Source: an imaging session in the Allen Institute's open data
# A neuron that barely took part, and neighbours that followed the drink

For eight minutes this mouse looked like an expert. A single neuron in her motor cortex had been coupled to a moving water spout, and she collected water on 37 of the first 41 trials. Then she failed on 17 of the last 20.

The neuron had little to do with either run. It produced only nine detectable bursts in twelve minutes. The spout was driven mostly by random flicker in the cell's faint glow, and it stalled when the whole field of view dimmed by about a tenth.

By accident, then, this is a session in which reward arrived almost regardless of what the chosen neuron did. It shows what the surrounding circuit does under those conditions. The recorded cells made little of the start tone or the approaching spout. Their clearest activity came after the water: some burst during drinking, some dimmed, and one switched on as the drinking wound down.

## The circuit and the task

Layer 2/3 of motor cortex is a recurrent network that combines sensory, frontal and thalamic input and passes it to the output neurons of layer 5. Brain-computer interface experiments ask whether this network can find the one cell on which reward depends and raise its activity. Usually it can. In a study of this task, the chosen cell's activity roughly doubled within 40 trials while most neighbours changed little, and brief bursts delivered most of the spout's travel in the last second before reward (Daie and colleagues, 2026, preprint).

Here a five-month-old, head-fixed female was imaged about 19 times a second, 125 micrometres deep in primary motor cortex. Her neurons carried the red calcium indicator jRGECO1a under the Thy1 promoter, which in cortex labels mainly pyramidal cells (Dana and colleagues, 2018). The laser is listed at 920 nanometres, far from the 1,100 used in that work, which might explain why the cells were so dim. She had also received a virus near the locus coeruleus, presumably to label noradrenaline axons, but nothing identifies any signal here as coming from them. The experimenter picked 19 profiles. Fourteen were the size of cell bodies, and five were smaller and may be dendrites or parts of cells. All are called cells below.

Each trial began with the spout withdrawing and a tone sounding. When the chosen cell, the conditioned neuron, grew brighter than a fixed threshold, the spout moved closer roughly 0.3 seconds later, in steps of about 0.7 millimetres that came faster the brighter the cell. Nine steps within ten seconds made water available. There were 61 complete trials, followed by a little over a minute without any task. How much training the mouse had already had is not recorded.

## The conditioned neuron supplied few of the steps

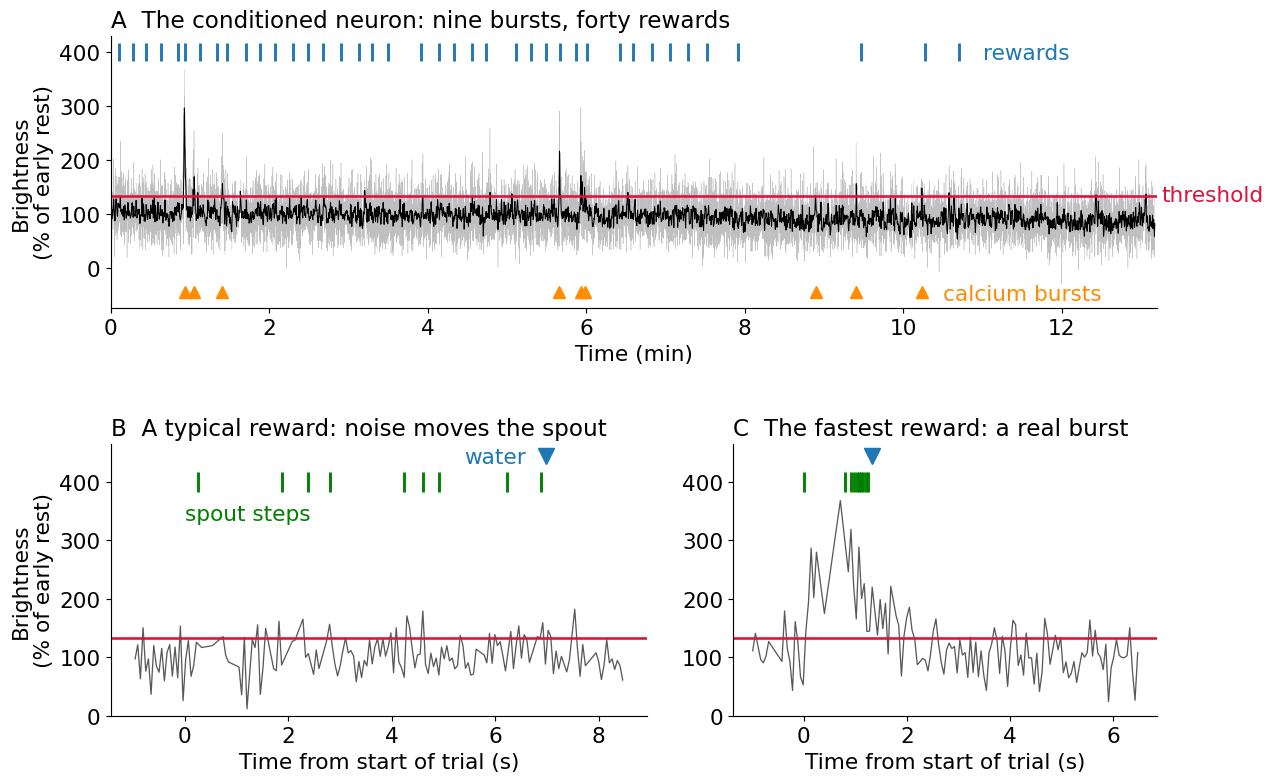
The conditioned neuron could fire strongly. Its nine bursts raised its brightness by about 55 to 180 percent, and when one came at the right moment it worked as intended. The four fastest successes, at 1.2, 3.1, 3.6 and 5.1 seconds, were all carried by bursts.

But bursts occupied only 2.4 percent of the task and accounted for 40 of the spout's 499 steps. On 33 of the 40 rewarded trials, no step followed a detectable burst. The spout crept in over a median of 7.5 seconds, typically making just two of its nine steps in the last second. That is the reverse of the published pattern.

The remaining steps came mostly from noise. The cell was so dim that its measured brightness jumped by about 31 percent from one image to the next, and the threshold lay only 33 percent above its resting level. About 93 percent of the signal's variance did not carry over even to the following image, and 84 percent of threshold crossings lasted a single image. Calcium does not clear from a cell that quickly. Across the 19 cells, the flicker shrank with increasing area nearly as expected from counting too few photons.

A simulated cell with the same resting brightness and the same noise, but no bursts and no knowledge of the task, earned 37 rewards on average, with a 95 percent range of 32 to 42. The mouse earned 40. The simulated spout was tuned on this session, where it reproduced 57 of the 61 outcomes from the real signal. Isolated spikes could be hidden in the noise, so the neuron need not have been silent. Its activity was simply not needed to explain the score.

The neuron showed no sign of learning, with three bursts in each third of the task, although so few could not reveal even a doubling. Five of the nine fell within about two seconds of a trial's start, a weak hint of task-related input. One possible reason for the lack of change is that reinforcement had little to select. Plasticity can favour the inputs that make a cell fire only if reward is likelier or sooner after it fires. Here bursts hastened a few rewards, but at first water came nearly every time anyway.

## A tenth less light ended the winning run

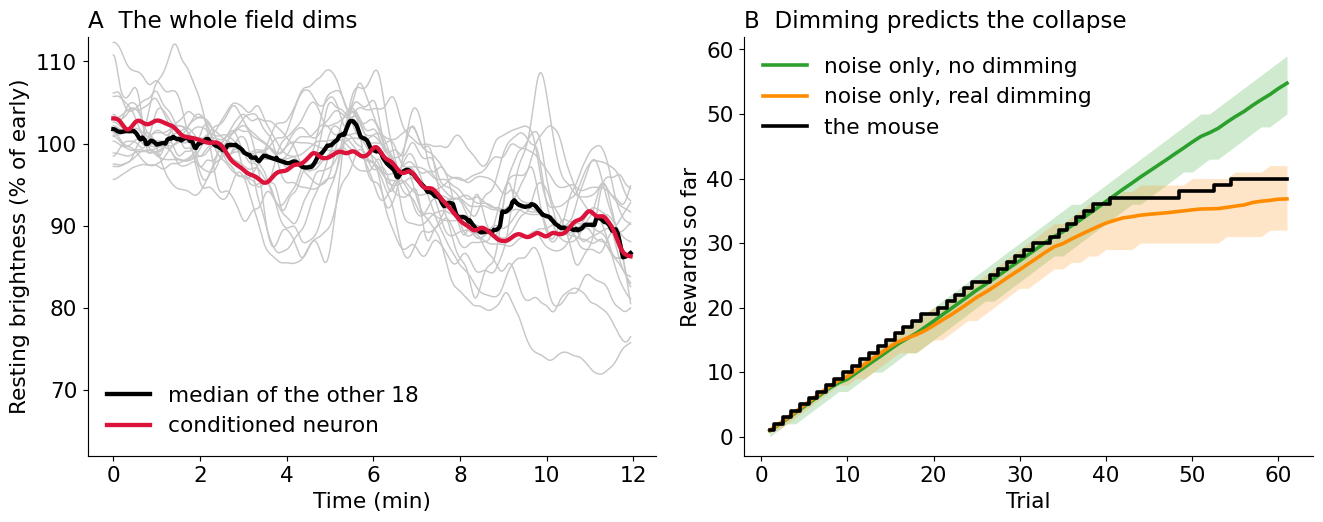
Between the first 20 trials and the last 20, the conditioned neuron's resting brightness fell by 10 percent. Every one of the other 18 cells dimmed too, by a median of 9 percent. The loss was therefore not specific to the neuron being conditioned.

Its effect was out of proportion to its size, because only the upper tail of the noise reached the threshold. The share of images above threshold fell from 17 to 8 percent, and the spout slowed from 1.3 to 0.7 steps per second. Success required 0.9. On failed trials the spout typically stopped two steps short.

The burst-free simulated cell collapsed in the same way. Given the real dimming, it won about 3 of the last 20 trials, as the mouse did. With its brightness held steady, it won 17.

Could the order be reversed, with lost rewards making the cortex quieter? The timing argues against this. The field was already 6 percent dimmer over trials 37 to 41, four of which were rewarded. It was also dimmer when only the waiting periods, away from licking and water, are compared. The cause is still uncertain. Bleaching of the indicator is a natural candidate, and the microscope reported no lasting shift in focus. Yet brightness recovered briefly near the sixth minute, which bleaching alone would not produce. A slow decline in arousal and background firing may have contributed.

## The mouse followed the spout more closely than these cells did

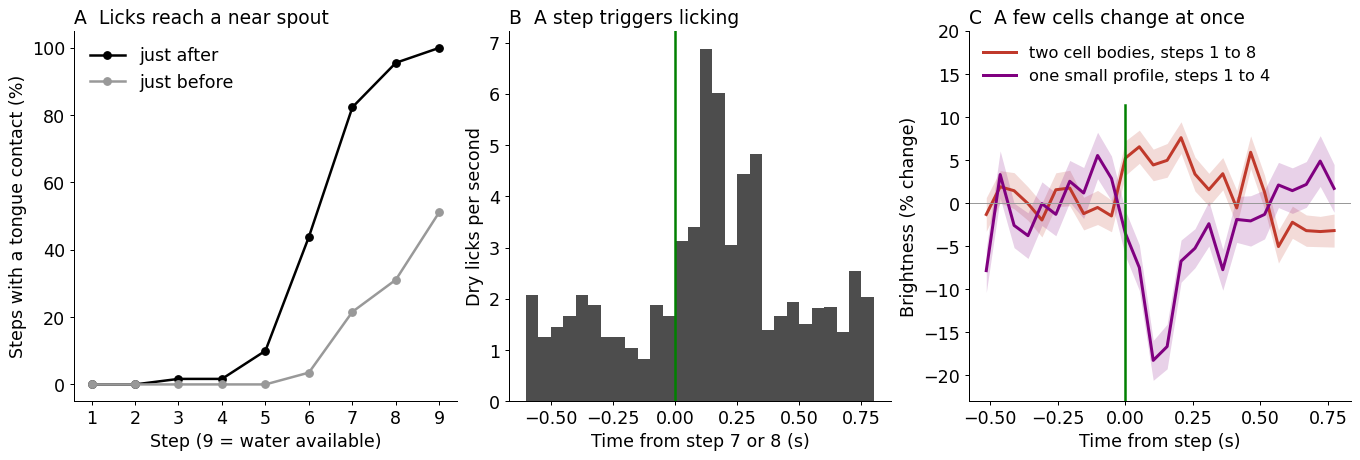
Because noise set their timing, the steps were close to a series of unpredictable sensory probes. The mouse reacted to them one by one. After the seventh and eighth steps, when the spout was within reach but still dry, her tongue touched it within 0.3 seconds on 85 of 96 occasions. Contacts peaked 0.10 to 0.15 seconds after the step.

Proximity alone does not explain this. When the spout then stayed put, licking fell from 4.8 to 1.7 contacts per second within about half a second. She tested each new position and then eased off. She was still doing so during the losing run, though less reliably, answering 12 of 17 such steps against 73 of 79 earlier. Her engagement may have waned, but she had not given up.

The first four steps almost never produced a contact, yet they had an effect. One small profile dimmed by about 19 percent, reaching its lowest point a tenth of a second after the step. This looks like fast inhibition, but it is probably movement. The fall was too abrupt for a calcium signal, and the image as a whole was disturbed after the same steps. The cause could be a flinch, a lick that fell short or vibration from the motor.

Against this brisk behaviour, the cell bodies responded faintly. Over the half-second after a step, two brightened reliably by about 4 percent and a third dimmed by as much. These changes began almost with the step itself, so they too may be movement. Only one cell changed reliably during dry licking, by 8 percent. None responded detectably to the start of a trial on the 20 occasions when no drink had just ended, but most of those came in the losing run, and changes below about 20 percent could have been missed. Six did change around trial starts overall, but most starts followed a drink, and the two events cannot be separated.

The quick lick probably runs from hearing or whisker touch through tongue and jaw circuits outside this small sample. That is a guess. Other work finds many cells in this area that do respond at trial start (Daie and colleagues, 2026).

## Drinking divided the population

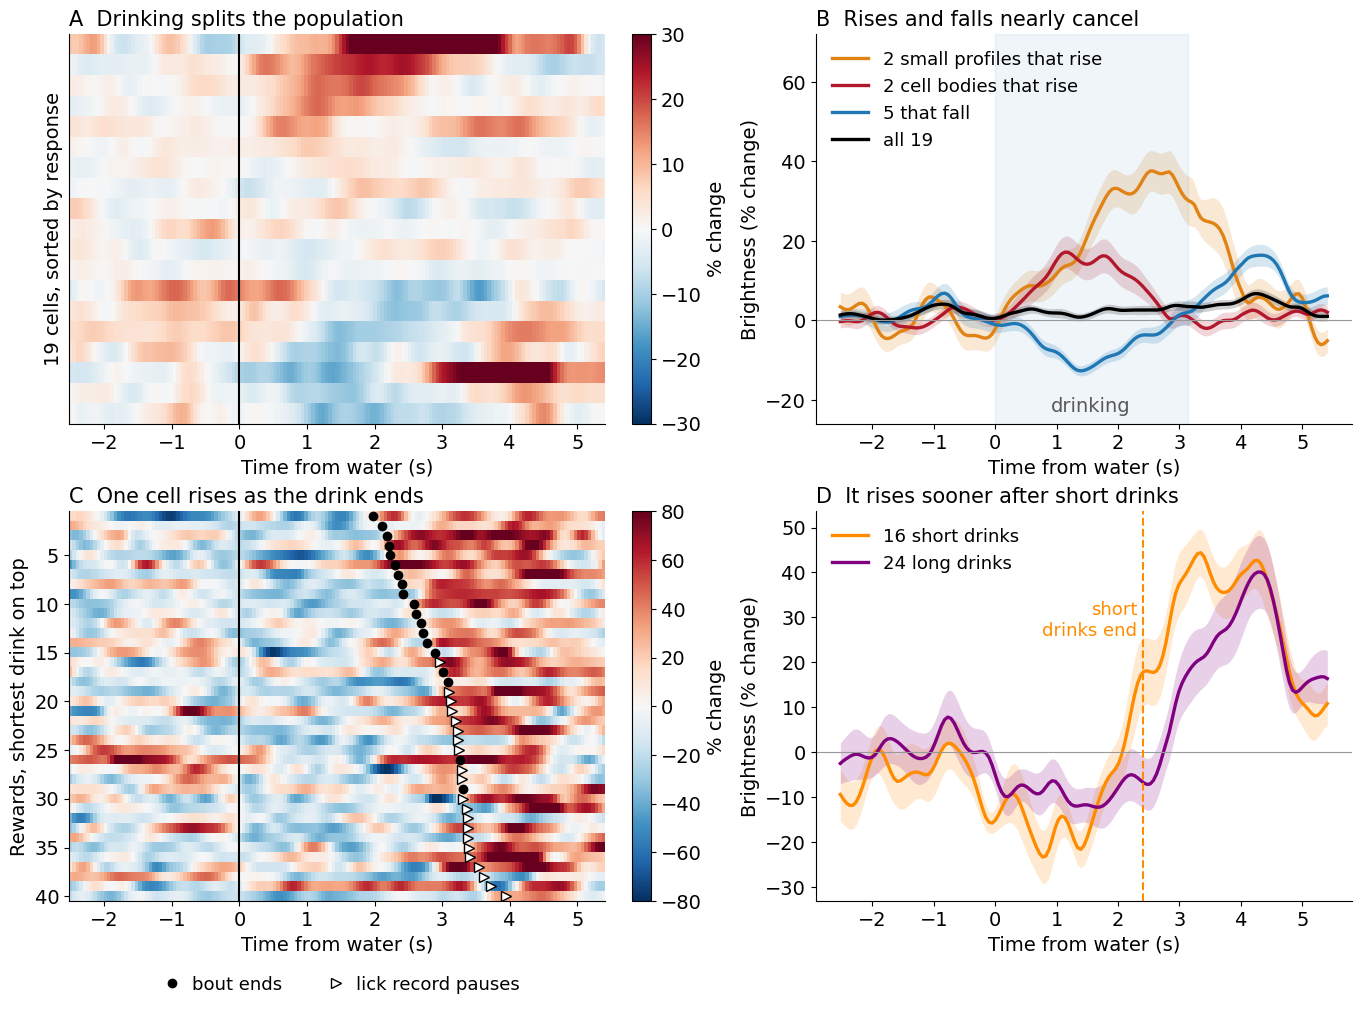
Water changed the picture. The mouse licked about eight times a second, in an unbroken bout of roughly three seconds. In the middle of that bout, 9 of the 19 cells differed reliably from their level while she waited for the spout. Four brightened, by 9 to 28 percent, and five dimmed, by 8 to 11 percent. The two largest rises belonged to small profiles, one of them the profile that the steps appeared to jolt. The average of all 19 moved by only about 2 percent. The conditioned neuron belonged to neither group.

The split held on alternate trials, and it survived removal of the signal common to all cells. It is therefore not a general glow from surrounding tissue or a uniform rise with arousal. The four brightening cells changed by only a few percent during dry licking, so tongue contact alone did not recruit them. They could reflect water, swallowing or the sustained rhythm of drinking, which dry licking never matched. Reward-related activity is known in several cell types of this area (Lee and colleagues, 2022).

The two halves of the result are not equally secure. Drinking displaced the brain by less than a micrometre, and the image was steadier than during waiting. The way each cell varied with image motion at other times predicts at most about 40 percent of the brightening, and little or none of it in the two full-sized cells of that group. But it predicts roughly half or more of the dimming in four of the five dimming cells.

Those cells may be inhibited during drinking. They may instead be driven by fidgeting and fall quiet when the mouse settles to drink, or they may partly slip out of focus. A population in which some cells rise while others fall is what local inhibition would produce, but this session does not prove that mechanism.

## Single cells joined only some of the drinks

The smooth averages hide how rarely individual neurons took part. Three full-sized cells, two of them from the brightening group, had a strong preference for drinking. Of their 30 bursts during the task, 21 peaked within three seconds after water, a window covering only 17 percent of the time. The other eleven full-sized cells together placed just 17 percent of their bursts there. One of the three fired all six of its bursts in that window. These events were large, raising brightness by about 50 to 200 percent, and they peaked 0.5 to 2.2 seconds after the water arrived.

Yet the three cells burst on only 8, 7 and 6 of the 40 rewards. At least one of them did so on 16 rewards, about as expected if each joined independently. A burst in one of these cells was thus fairly good evidence that the mouse was drinking, while drinking was a poor predictor of a burst. The preference was not absolute either, since one of the three also tended to brighten after failed trials.

A plausible mechanism is a drive that arrives with every drink but brings each cell only near its bursting threshold. Small differences in local input would then decide which cells cross it. If so, a downstream neuron would need to pool many such cells to register every drink.

## One neuron rose as the drink ended

The most repeatable pattern belonged to one of the dimming cells, shown in the lower half of the last figure. It sat about a tenth below its waiting level during drinking. In the second after the bout's last recorded lick, it stood 31 percent above that level, and it was above it on 35 of the 40 rewards. Licks went unrecorded between trials, so the bout's true end was seen on only 19 drinks, but the rise was as large on those. The cell's average time course on alternate trials was nearly identical, with a correlation of 0.96. Image motion predicted a slight fall at that moment, so it does not explain the rise.

The timing shifted with the mouse's behaviour. On 16 short drinks, ending around 2.4 seconds, the cell was already 24 percent up between 2.4 and 3.1 seconds. On 24 longer drinks it was still at its waiting level then. The link was loose, however. The short drinks came in one stretch of the session, and on the six long drinks before that stretch the cell was about a third up by three seconds, while she was still licking. After short drinks it was active more than a second before the spout withdrew, so withdrawal was not the trigger.

Nor did it respond to every halt of the tongue. When dry licking ended on ten failed trials, it stayed 6 percent below its waiting level. Those trials held only 3 to 11 licks each, so the cell could mark the end either of consumption or of any long, rhythmic bout.

This cell could be rebounding from inhibition, sensing that the water is gone, or accompanying a swallow or a change of posture. It was also one of the two that brightened slightly with steps. Cerebellar Purkinje cells are known to ramp up before lick bouts end (Gaffield and colleagues, 2022), and a related signal arriving through the thalamus is one guess.

Its timing matters for another reason. In this task, cells active between reward and the next trial resemble preparatory neurons and show the largest changes in connectivity with learning (Daie and colleagues, 2026). This cell would pass for one. In the second before a trial it was 25 percent up if the previous trial had been rewarded, but 5 percent down if that trial had failed. It appears to report the drink just finished.

## A weak shared pattern came with movement, even without the task

Overall the cells were only weakly correlated. Over half-second intervals the average pair had a correlation of 0.05, and the strongest reached 0.28. Noise makes these figures underestimates.

There was structure nonetheless. About five cells tended to rise together, three of them among those that dimmed during drinking, and the conditioned neuron was loosely attached to this group. In the 72 seconds after the task, with no tones or water, largely the same pairs went together. Across all 171 pairs, the pattern after the task matched the pattern during it with a correlation of 0.54, where chance would rarely exceed 0.16. Leaving out the drinking periods hardly changed the match. Much of it, however, came from two brief episodes in which the image was disturbed. Without those 14 seconds it fell to 0.26.

The task therefore was not needed to produce this grouping. During the task too, the group was most active when the image was disturbed, with a correlation of about 0.4, which suggests shared input related to body movement. Movement of the tissue itself could produce some of the same pattern, and the two cannot be separated here. The positions of the cells were not available, so whether the group's members were close neighbours is unknown.

## What the session shows

These are 19 hand-picked, dim cells in one mouse over thirteen minutes, and their proportions should not be taken as those of motor cortex. Within that limit, the session separates three things that usually travel together: earning rewards, attending to the task and controlling a neuron. The mouse did the first two with very little of the third. The conditioned neuron, whose bursts scarcely affected the score, did not detectably change. Its neighbours kept track of a different sequence, the drink and its ending, with cells that joined occasionally in the middle and one that usually rose near the finish.

